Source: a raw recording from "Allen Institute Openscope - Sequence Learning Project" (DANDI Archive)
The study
Head-fixed mice on a running wheel passively watch three 2 s greyscale natural movie clips (A, B, C) while two-photon microscopy images four visual cortical areas at two depths each. Random-order sessions come before and after training on the fixed sequence A-B-C. The study asks whether cortical neurons come to predict a learned sequence, and whether this is common to several areas.

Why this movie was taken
It is one of many recordings, not chosen for what it shows. Awake female mouse 677038 (109 days, Cux2-CreERT2;Camk2a-tTA;Ai93), two earlier training sessions on record, 42 min into a random-order session; posteromedial visual cortex (PM), 269 µm deep. GCaMP6f in upper-layer excitatory neurons brightens when a cell fires. Left: fluorescence, fixed contrast. Right: same field as dF/F against each pixel's median in this clip, black 0%, white +39%; steady signal is hidden and speckle is noise. 142 frames, 0 to 59.26 s, about 0.42 s apart (4 raw frames averaged), smoothed; pixels 1.19 µm. Motion-corrected by the authors; no bleaching correction. Running speed 0 throughout. Onsets (s): A 10.8, 22.8, 24.8, 26.8, 28.8, 42.8, 56.8; B 2.8, 4.8, 18.8, 32.8, 38.8, 50.8; C -1.2, 0.8, 8.8, 12.8, 14.8, 34.8, 40.8, 46.8, 48.8, 54.8, 58.8; grey 6.8, 16.8, 20.8, 30.8, 36.8, 44.8, 52.8.

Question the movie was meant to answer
Which cells change in fluorescence, when, and is there any consistent relation to the clips or grey screen?

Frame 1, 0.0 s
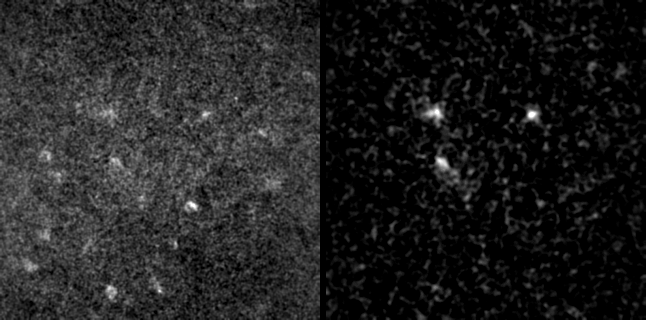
Excitatory neurons in the upper layers of PM, a higher visual area, carry GCaMP6f here. In these cells, action potentials open voltage-gated calcium channels; the calcium binds the indicator, which brightens within tens to hundreds of milliseconds and fades over roughly a second or less, so each flash reports recent spiking, probably a burst, rather than single spikes. Such neurons combine input from V1 and thalamus with feedback and local inhibition, and in other recordings most fire sparsely and vary between repeats. The experiment asks whether they follow the clips themselves or also come to predict the trained order A-B-C; random order tests the first more directly.

The mouse is still, 1.2 s into clip C. Only three sites stand well above their own medians: two in the left-centre of the field and a compact one to their right. The lower left-centre site has a fainter tail, perhaps dendrite or neighbouring neuropil. The brightest soma in raw fluorescence, near the centre, is absent from the dF/F map, so its calcium is near its usual level; its brightness may reflect strong expression or persistent activity. Most of the network is quiet, and these three cells may be responding to C or firing spontaneously or from earlier activity; one frame cannot say.

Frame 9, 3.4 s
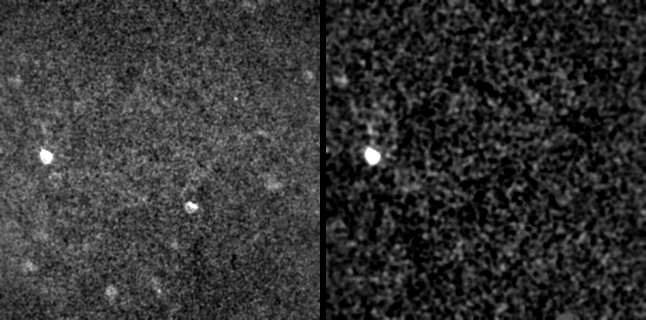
A neuron near the left side of the field has just fired strongly, probably in a burst. Its soma was near its usual level 0.1 s into clip B, and by 0.6 s it is bright enough to saturate the dF/F scale. The abrupt rise confined to one soma fits spike-driven calcium entry, and the timing fits an onset or early-scene response to B, though one trial cannot exclude spontaneous firing. The same soma had also brightened weakly at 1.3 s, 0.5 s into C, so it is not silent outside B. Faint signal just above it could be a dendrite or a neighbour.

Two of the three earlier cells dimmed steadily from 0.4 s, as expected once spiking stops and calcium is cleared; the upper left-centre one stayed raised until 0.8 s, so it probably spiked again. After C restarted at 0.8 s, only the two left-centre sites returned, faintly, 0.9 s in. Any C response is therefore weak here, although adaptation to the immediate repeat could reduce it.

The dF/F background is slightly raised across the field, as it was about 0.5 s after C restarted. This may be clip-evoked neuropil activity, but screen light or small axial movement could mimic it.

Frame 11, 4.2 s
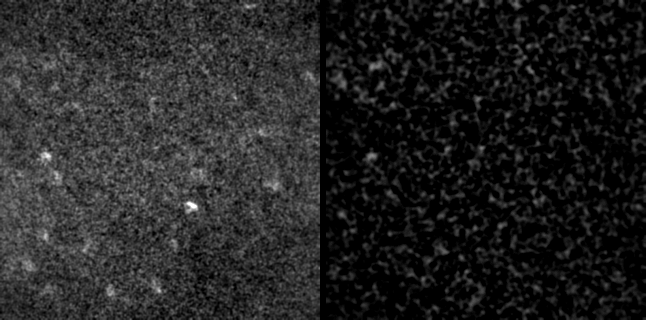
The left-hand neuron has stopped its strong firing while clip B is still playing, so its response was brief rather than sustained through the scene. Its soma is smaller but still saturates the dF/F scale at 1.0 s into B, then is only slightly above its usual level by 1.4 s. Fading this fast fits pumps and exchangers clearing calcium and GCaMP6f releasing it, with few new spikes to replace it. If the clip drove the burst, the trigger was probably B's onset or an early feature, with inhibition, adaptation or a changing image ending it. B restarts at 4.8 s, so a repeat around 5.4 s would support that reading over spontaneous firing.

No other soma took over with a comparable rise, so activity here remains sparse. The dF/F background has fallen across the whole field, compatible with waning neuropil activity, though screen light or axial movement remains possible.

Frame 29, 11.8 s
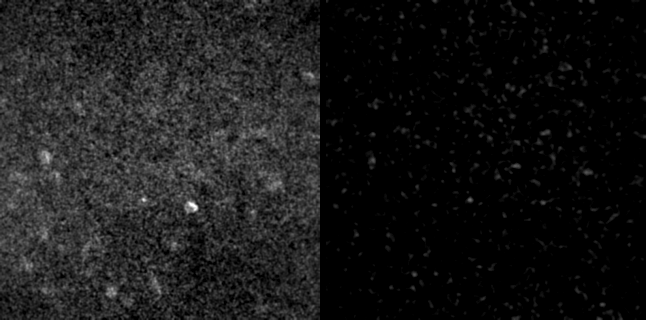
PM's excitatory neurons keep firing sparsely, one or two at a time, and the proposed B response does not repeat here. At 5.5 s, 0.7 s into the repeated B, no left-side soma brightens strongly, although the earlier burst was still saturated at 1.0 s. That favours spontaneous or state-dependent firing, although adaptation to the repeat could also suppress a real response.

A left-side neuron, just beneath its faintly glowing neighbour, then fires as the screen turns grey: its soma is at its usual level late in B, saturated at 7.1 s, 0.3 s into the blank, still bright at 8.0 s and cleared by 8.8 s. The end of B, recurrent activity or chance could have driven it. A compact cell left of the steadily bright central soma is saturated at 9.2 s, 0.4 s into C, and silent by 10.5 s. It had risen weakly at the same moment of an earlier C, so a brief early-C response is plausible. A bottom-edge cell brightens modestly from mid to late C.

The background stays level through grey, then falls in late C, as it did in the first C, and remains low in A. That makes it look tied to the screen's content, through light reaching the detector or shared neuropil activity.

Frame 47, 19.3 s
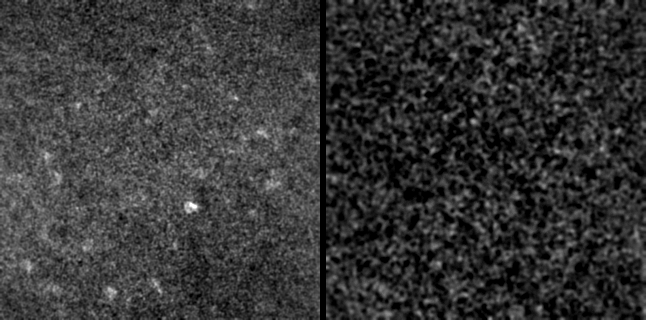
The sparse, changing firing continues, and B again fails to recruit the left-hand neuron. At 19.3 s, 0.5 s into B and after 2 s of grey, no soma stands out, whereas that neuron saturated the scale at 0.6 s in its first trial. The preceding blank makes adaptation to an immediate repeat a less likely excuse, so its burst was probably spontaneous or state-dependent.

The neuron just above the steadily bright central soma fires briefly at 12.2 s, 1.4 s into A. A different neuron, in the lower left, saturates at 13.0 s, only 0.2 s into C, and is gone by 13.4 s; its spikes may have begun late in A. The earlier C candidate stays silent in both C trials here. An upper-right neuron flashes 0.3 s into the second C, and the upper left-centre cell glows from 1.9 s into the first C to 1.2 s into the second, so the restart did not trigger its first spikes. A small lower-left soma rises late in grey and clears in early B.

The diffuse background is lowest at 12.2 s in A and highest at 19.3 s, about the same moment of B as its earlier peak. The tissue does not shift sideways then, so a clip-locked source, screen light or neuropil, explains it better than lateral brain movement.

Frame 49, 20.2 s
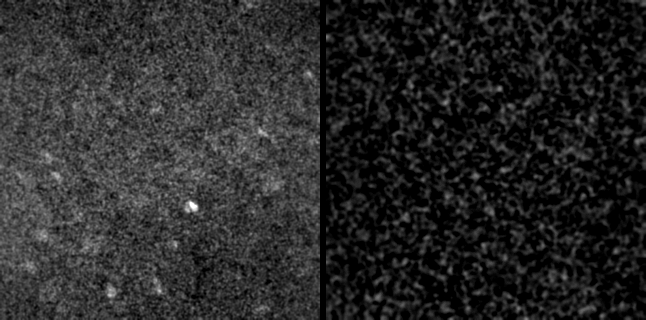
PM's excitatory neurons stay almost silent through the middle of this B trial. The left-hand neuron that saturated the scale 1.0 s into the first B shows no transient at 19.8 s, the matching moment, nor at 20.2 s. That rules out a merely delayed strong response here and further favours spontaneous or state-dependent firing in the first trial.

One soma in the upper right brightens modestly at 19.8 s and is near its usual level by 20.2 s. A few spikes could cause this, with calcium cleared soon afterward, and it is probably the cell that flashed in an earlier C. Firing in both would argue against selectivity for one clip; a B response would need to recur about 1 s into B.

The diffuse background falls across the field without any lateral shift, as it did between 0.6 and 1.4 s of the first B. This repetition supports a clip-locked source: screen light leaking into the detector or, less securely, shared neuropil activity.

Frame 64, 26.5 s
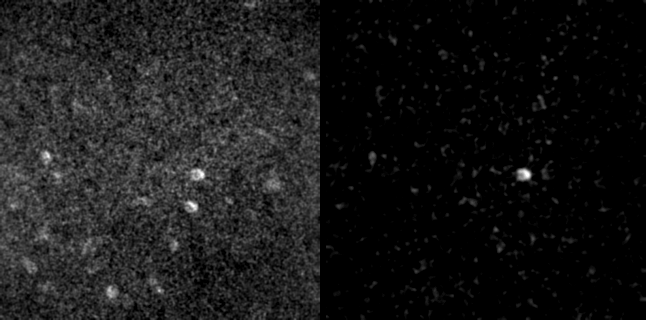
A neuron near the lower edge, left of centre, fires strongly during the first A of this run, then falls quiet as A repeats. It is near its usual level at 22.3 s, late in the grey screen, and saturated 0.7 s into A, with a thin process lit beside its soma. This is probably a dendrite, loaded with calcium by back-propagating spikes. The process is gone by 24.0 s while the soma stays saturated to 24.4 s, as expected if thin dendrites clear calcium faster.

The soma is only modestly raised 0.4 s into the second A and no longer stands out at 1.7 s, whereas it was still saturated at 1.6 s in the first. The prolonged response therefore did not repeat; adaptation or a spontaneous burst could explain this.

The neuron just above the steadily bright central soma fires 1.3 to 1.7 s into the second A. It missed the A just before but fired 1.4 s into the A at 10.8 s, so with two hits in three trials at the same moment, a late-A response is plausible. The compact cell left of the central soma, an early-C candidate, also fires 0.8 s into this A, so it is not selective for C.

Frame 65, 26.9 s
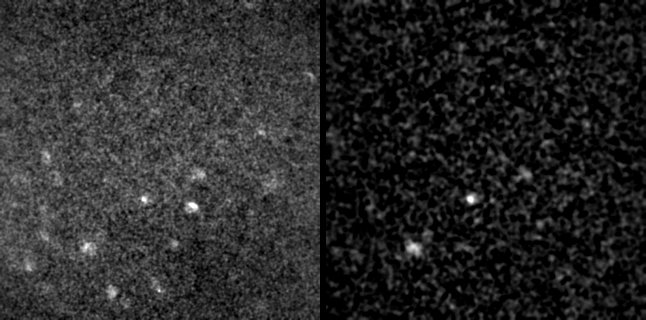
Activity passes from one small set of PM neurons to another as A begins a third time. The neuron above the steadily bright central soma loses most of its signal within 0.4 s, so its late-A firing was brief and it has added few new spikes since, leaving GCaMP6f to release its calcium. Meanwhile a compact cell left of the central soma and a broader lower-left soma brighten; both sat near their usual levels at 26.5 s.

These are probably the two cells that brightened early in separate C trials. If so, their firing is not selective for C. A transition response shared between clips is possible, but at 0.1 s after A's onset, visual delay and indicator rise leave little time, so the spikes may have begun late in the previous A or spontaneously.

The diffuse background also rises without an obvious sideways shift, again near a clip boundary. That keeps screen light or shared neuropil activity plausible, though axial movement could contribute.

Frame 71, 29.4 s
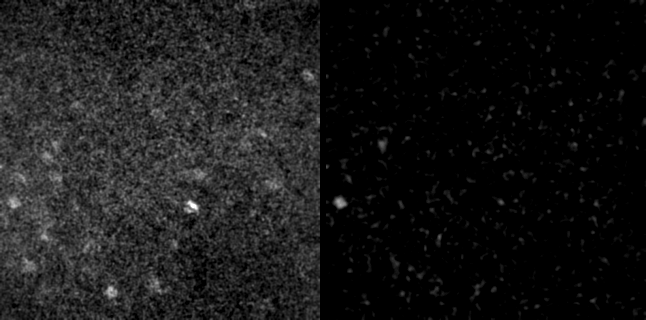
The neuron just above the steadily bright central soma strengthens its case for a late-A response. It saturates 1.4 s into the third A of this run, with fine processes lit around it that are probably its dendrites, stays bright at 1.8 s, and fades just after A restarts. It also began firing 1.3 to 1.4 s into the previous A and into the A at 10.8 s. A late-scene feature could drive these bursts, with calcium cleared when spiking stops. The cell missed the first A of the run, so three of four trials is suggestive, not proof; its timing is more consistent than its occurrence.

The neuron near the lower edge, which fired early in the first A of the run, brightens again 0.9 s into the third, more weakly. An upper-left soma saturates at the same moment and decays within a second.

The two cells lit at the third A's onset stay quiet 0.2 and 0.6 s into the fourth, which weakens a transition response. A left-side soma fires briefly instead, followed by a modest rise at the far-left edge. Repeating A therefore recruits a changing, sparse set of cells.

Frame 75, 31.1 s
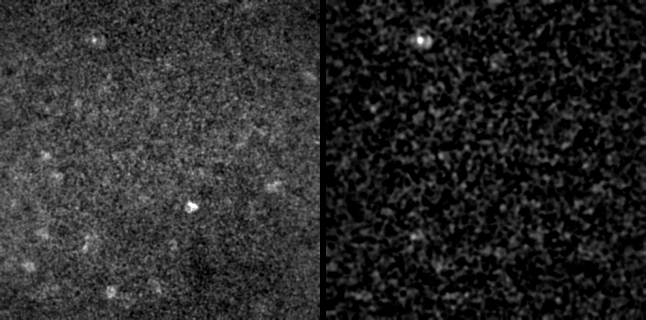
Sparse firing keeps moving between cells as the fourth A of the run ends, and the neuron just above the steadily bright central soma misses this trial. It stays near its usual level 1.5 and 1.9 s into A, so it has now fired late in three of five A trials. Yet each time it began at 1.3 to 1.4 s, so an unreliable but well-timed response fits better than random bursts. Visual cortical neurons in other work answer natural movies this way, with temporally precise but stochastic spiking episodes (PMC8397750); suppression by repetition is also possible. The lower-edge neuron is also quiet at 1.0 s.

The far-left cell clears its calcium within 0.4 s. An upper-left soma then fires, bright at 1.5 and 1.9 s and gone by 0.3 s into grey. A second neuron, nearer the top, starts rising before A ends and strengthens in grey, so the blank cannot have triggered its first spikes.

The diffuse background rises around grey onset, which fits screen light or shared neuropil activity.

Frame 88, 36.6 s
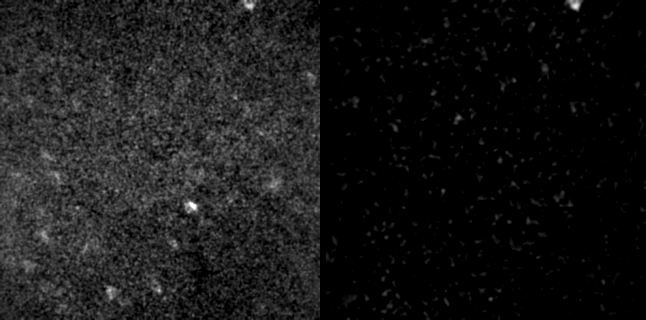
PM's excitatory neurons continue to fire one or two at a time, and B recruits a new cell rather than the earlier one. The near-top neuron clears most of its calcium by 31.9 s, so its burst ended during grey. A soma at the left edge saturates 0.4 s into B, is still saturated at 33.6 s and no longer stands out by 34.9 s. It lies about 70 µm from the neuron that fired in the first B, which is barely raised now, so that neuron has answered one of four B trials. A soma-sized spot at the top edge also flashes at 34.0 s.

During C, the compact cell left of the steadily bright central soma brightens modestly at 0.5 and 0.9 s, at about the time of its earlier C events, so its early-C response gains support. At 1.3 s two left-centre sites glow faintly, close to the phase at which they were lit at the start. A neuron at the top edge then fires late in C.

The diffuse background dips near the B-to-C boundary, recovers, and drops again late in C, as in earlier C trials. That strengthens a clip-locked source, most simply screen light.

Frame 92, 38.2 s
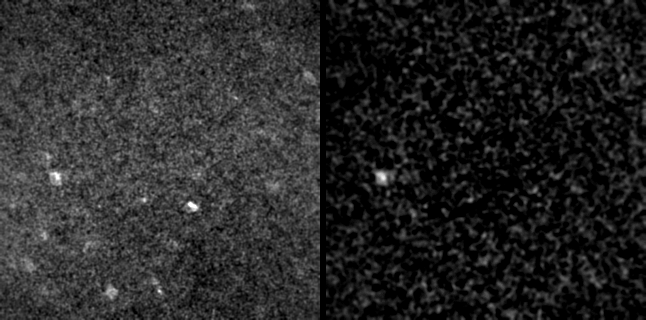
A left-side neuron fires in two separate bursts while the screen is grey, so it can fire without a moving image. Its soma saturates 0.2 s into the blank, stays bright at 0.6 s, is near its usual level at 1.0 s and brightens again at 1.4 s. The rebound requires new spikes, unless axial movement briefly hid the cell, which is less likely because nearby somata remain visible. Its position beneath a faint neighbour suggests it is the cell that fired in the first grey period. The first burst could be a response to C ending, although its spikes may have begun just before; the second looks more like recurrent or spontaneous drive.

The top-edge neuron clears most of its calcium within 0.4 s, and a lower-left cell rises modestly at grey onset, then fades.

The diffuse background rises at grey onset, dips and climbs again under a constant screen, so screen light cannot be its only source; neuropil activity or movement probably contributes.

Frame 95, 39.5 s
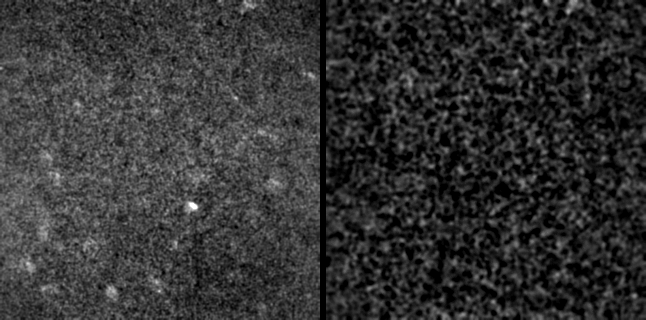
The left-side neuron continues its second grey-period burst, then falls quiet around the change to B. Its soma is still at least as bright at 38.7 s, 1.9 s into the blank, so it has kept spiking since 38.2 s; this further favours recurrent or spontaneous drive over a response to C ending. By 0.3 s into B only a faint trace remains, and by 0.7 s none. For calcium to clear that far, firing probably stopped close to B's onset, leaving little time for the new scene to suppress it.

No left-side soma fires at 0.3 or 0.7 s into B, although the proposed B responder was bright at 0.6 s in the first B. It has now answered only one of five B trials, so a reliable response is unlikely. The top-edge neuron brightens slightly at 39.5 s, too weakly to separate from the general rise.

The diffuse background is low late in grey and rises by 0.7 s into B, as in early B before, which supports a clip-locked component such as screen light.

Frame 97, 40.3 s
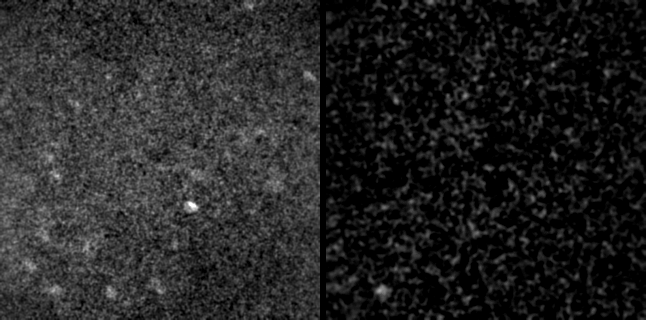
A lower-left excitatory neuron starts to fire late in this B trial, while the rest of PM stays near its usual level. Its soma does not stand out at 1.1 s into B but is moderately bright at 1.5 s. Because it rises while the surrounding signal falls, shared light cannot explain it; a few spikes probably can. No soma rose clearly at 1.4 s in the first or third B, so a reliable late-B response is not supported. It sits where a soma rose late in an earlier grey period and glowed into B onset, well away from the cell that rose at the last grey onset. Firing in both grey and B suggests it is not tied to one clip.

Two faint, broad patches in the upper left and left-centre at 1.1 s are gone by 1.5 s, probably defocused cells or neuropil, if not noise.

The diffuse background falls between 0.7 and 1.5 s into B, as in earlier B trials. That strengthens a clip-locked component, most simply screen light, although shared neuropil activity could follow the clip too.

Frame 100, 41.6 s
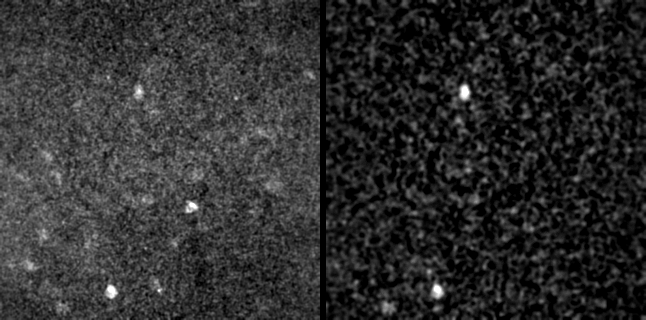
PM's excitatory neurons become busier around the change from B to C, as several cells fire in quick succession. The lower-left neuron brightens further at 40.8 s, then clears its calcium by 0.4 s into C. A second soma also rises briefly at the switch, as a faint ring, as expected when GCaMP6f is excluded from the nucleus; it is probably the lower-left cell that flashed at two earlier clip changes.

An upper-left neuron climbs from the boundary until it saturates 0.8 s into C. Its rise begins too early for C to have triggered its first spikes, though the scene may have driven the later ones. It lies about 45 µm from the cell that rose 0.8 s into an earlier C, so it adds no repeat.

The compact cell left of the steadily bright central soma does repeat: it rises weakly at 0.4 s, as in three earlier C trials, although it missed two others. A far-left soma in the lower part of the field, which rose at the last grey onset, flashes at the same moment. The lower-edge neuron, which fired early in A, then saturates at 0.8 s, so it is not A-selective.

The background rises again early in C, favouring a clip-locked component.

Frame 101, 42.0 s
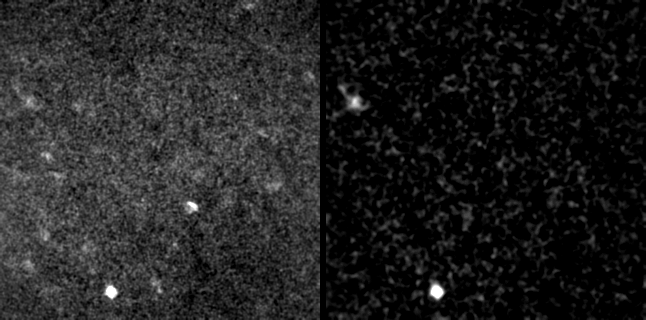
PM's lower-edge neuron keeps firing through mid-C while an upper-left neuron falls quiet. The lower-edge soma is larger and more uniformly saturated at 1.2 s into C than at 0.8 s, so it has probably added spikes faster than calcium could be cleared. It did not stand out at this phase of the movie's first C, which argues against a reliable C response.

The upper-left neuron drops from saturation to near its usual level within 0.4 s. This suits a burst that ended soon after the last frame, but it is fast even for GCaMP6f. The steadily bright central soma is unchanged and the field has not shifted, so movement is not an obvious cause.

A neuron near the upper part of the left edge newly brightens, with a process extending up from its soma, probably a dendrite sharing in spike-driven calcium entry. The same place glowed faintly 1.3 s into the previous C, so a mid-C response is possible. The left-centre cell seen at that phase of two earlier C trials stays quiet.

The background falls field-wide, as in earlier late-C periods, supporting a clip-locked component.

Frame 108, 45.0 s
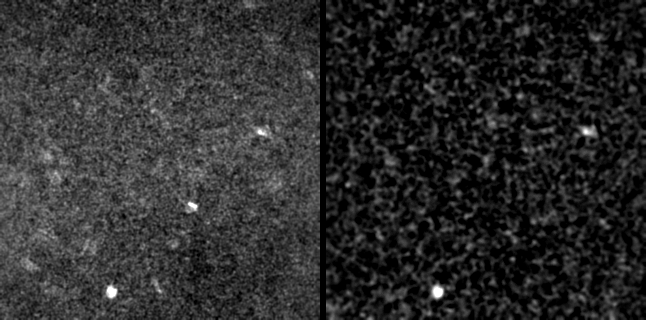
PM's lower-edge neuron stays saturated from mid-C through A and 0.2 s into grey. Staying lit for over 3 s, well beyond GCaMP6f decay, requires repeated spiking; its soma dims and shrinks by the end of A, so firing has probably slowed. Because the activity crosses both clip boundaries, it looks more like a persistent active state than a response to one scene.

A top-edge neuron fires strongly 1.6 s into C, with a thin process lit below it, probably a dendrite. Its soma is still bright 0.1 s into A and mostly cleared by 0.9 s. It is probably the cell that fired 1.8 s into the previous C, which makes it a late-C candidate, though earlier C trials showed no such event.

The neuron above the central soma stays quiet late in A, so it has answered three of six A trials. The upper-left soma that fired late in an earlier A fires again, but at 0.9 s rather than 1.5 s. The upper-right neuron brightens weakly 0.5 s into A and again at grey onset; its local rise exceeds the shared background change.

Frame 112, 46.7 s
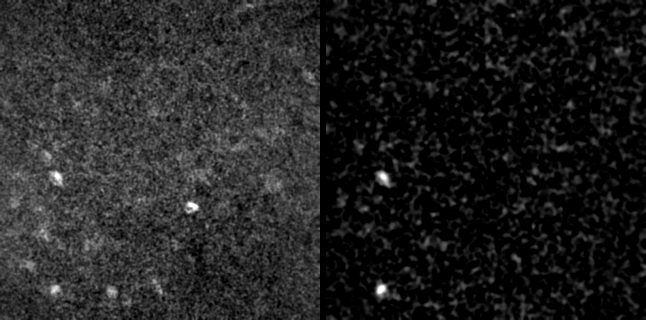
PM's left-side neuron beneath its faint neighbour becomes the strongest grey-screen candidate so far. Its soma is near its usual level 0.2 s into this blank, bright at 0.6 s, saturated at 1.0 and 1.4 s, and fading by 1.9 s. The rise therefore starts after the clip ends, which suits delayed or recurrent drive better than leftover calcium. A short process lit beside the soma is probably a dendrite. It has now fired in three of six grey periods, beginning 0.2 to 0.6 s after onset each time, and no clip so far has set off a comparable rise. That is a real tendency, but half the blanks drew no response.

The lower-edge neuron clears most of its calcium by 45.4 s, so its persistent firing has ended, and the upper-right neuron's burst was brief.

A small lower-left neuron brightens from 45.8 s and saturates before C starts, so C cannot have triggered it. It also fired late in an earlier grey period and late in B; with random clip order, spontaneous firing is the simplest explanation.

The background falls slightly under a constant screen, so something besides screen light, neuropil or axial movement, also contributes.

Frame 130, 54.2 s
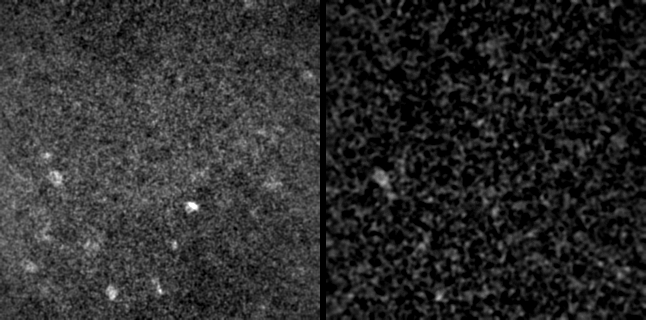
C brings back two neurons seen earlier, while PM's left-side neighbours take turns firing. The compact cell left of the steadily bright central soma fires 0.3 to 0.7 s into the first C, then stays quiet in the next; it has now answered five of eight C trials checked at that phase. A left-centre soma and an adjacent spot, perhaps dendrite, flash at 1.1 s, as it did 1.2 to 1.3 s into two earlier C trials, with no strong event in another clip or grey. The two cells follow C at different moments, but not in every trial.

In the second C, a lower-left neuron and the usually faint upper left-side neuron saturate together at 0.8 s. The left-side cell dims until B begins, then rises again to saturation at 0.5 s before mostly clearing in grey. This second rise needs new spikes, and its timing matches the first B, so B may have driven it, but four B trials between failed.

The lower left-side neuron is modestly raised 1.4 s into this blank, its fourth of seven grey periods. The top-edge candidate is quiet late in both C trials, so it weakens.

The background nearly vanishes late in C again, supporting a clip-locked component.

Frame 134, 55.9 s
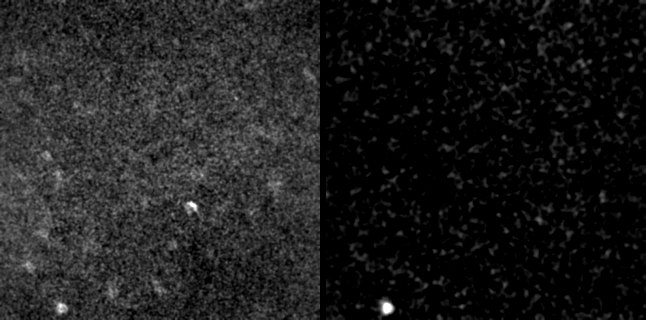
PM's lower left-side neuron turns its modest grey-period rise into a strong burst. Its soma is modestly raised 1.4 s into the blank and saturates by 1.8 s, with a dimmer centre where the nucleus probably excludes GCaMP6f. It stays bright but dimmer 0.3 s into C and is near its usual level by 0.7 s. Firing probably stopped around the switch, as it did at an earlier grey-to-B change. This strengthens a grey-related tendency, perhaps from recurrent drive released without a moving image, but this burst began later than the others and three of seven blanks lacked one.

A bottom-edge neuron is only faintly raised 0.7 s into C, then saturates at 1.1 s while the surrounding signal collapses, which points to its own spiking rather than shared light. It is not the lower-edge neuron of the long A and C bursts, which lies about 65 µm away. A cell at its position rose weakly from 0.9 s into a C trial early in the movie, so a mid-C response is possible, but it also fired late in the last B.

The background drop at mid-C again fits a clip-locked component.

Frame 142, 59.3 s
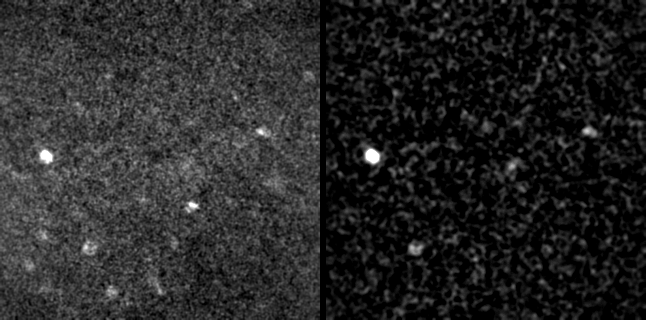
The usually faint upper left-side neuron fires strongly from mid-A and carries on into C. Its soma is near its usual level 0.8 s into A, bright at 1.2 s, then saturated from 1.6 s to 0.5 s into C, so spikes were probably added after the first burst. A could have triggered it, but C could not. As the proposed B responder, it is not B-selective.

A neuron below and left of the central soma saturates as C ends and fades in early A. An upper-right neuron saturates 0.4 s into A, fades by 1.2 s, then saturates again at 1.6 s, a second burst. A compact spot about 17 µm from the neuron above the central soma flashes at the same moment; that neuron itself stays quiet, so it has fired late in three of seven A trials. A ring-like lower-left soma brightens modestly by the switch.

The bottom-edge neuron clears its calcium by early A. The background rises early in both clips, keeping a clip-locked component likely. Overall, sparse, variable firing dominates this minute. No cell followed a clip or grey in every trial, but a few returned at the same phase of one stimulus more often than chance predicts.

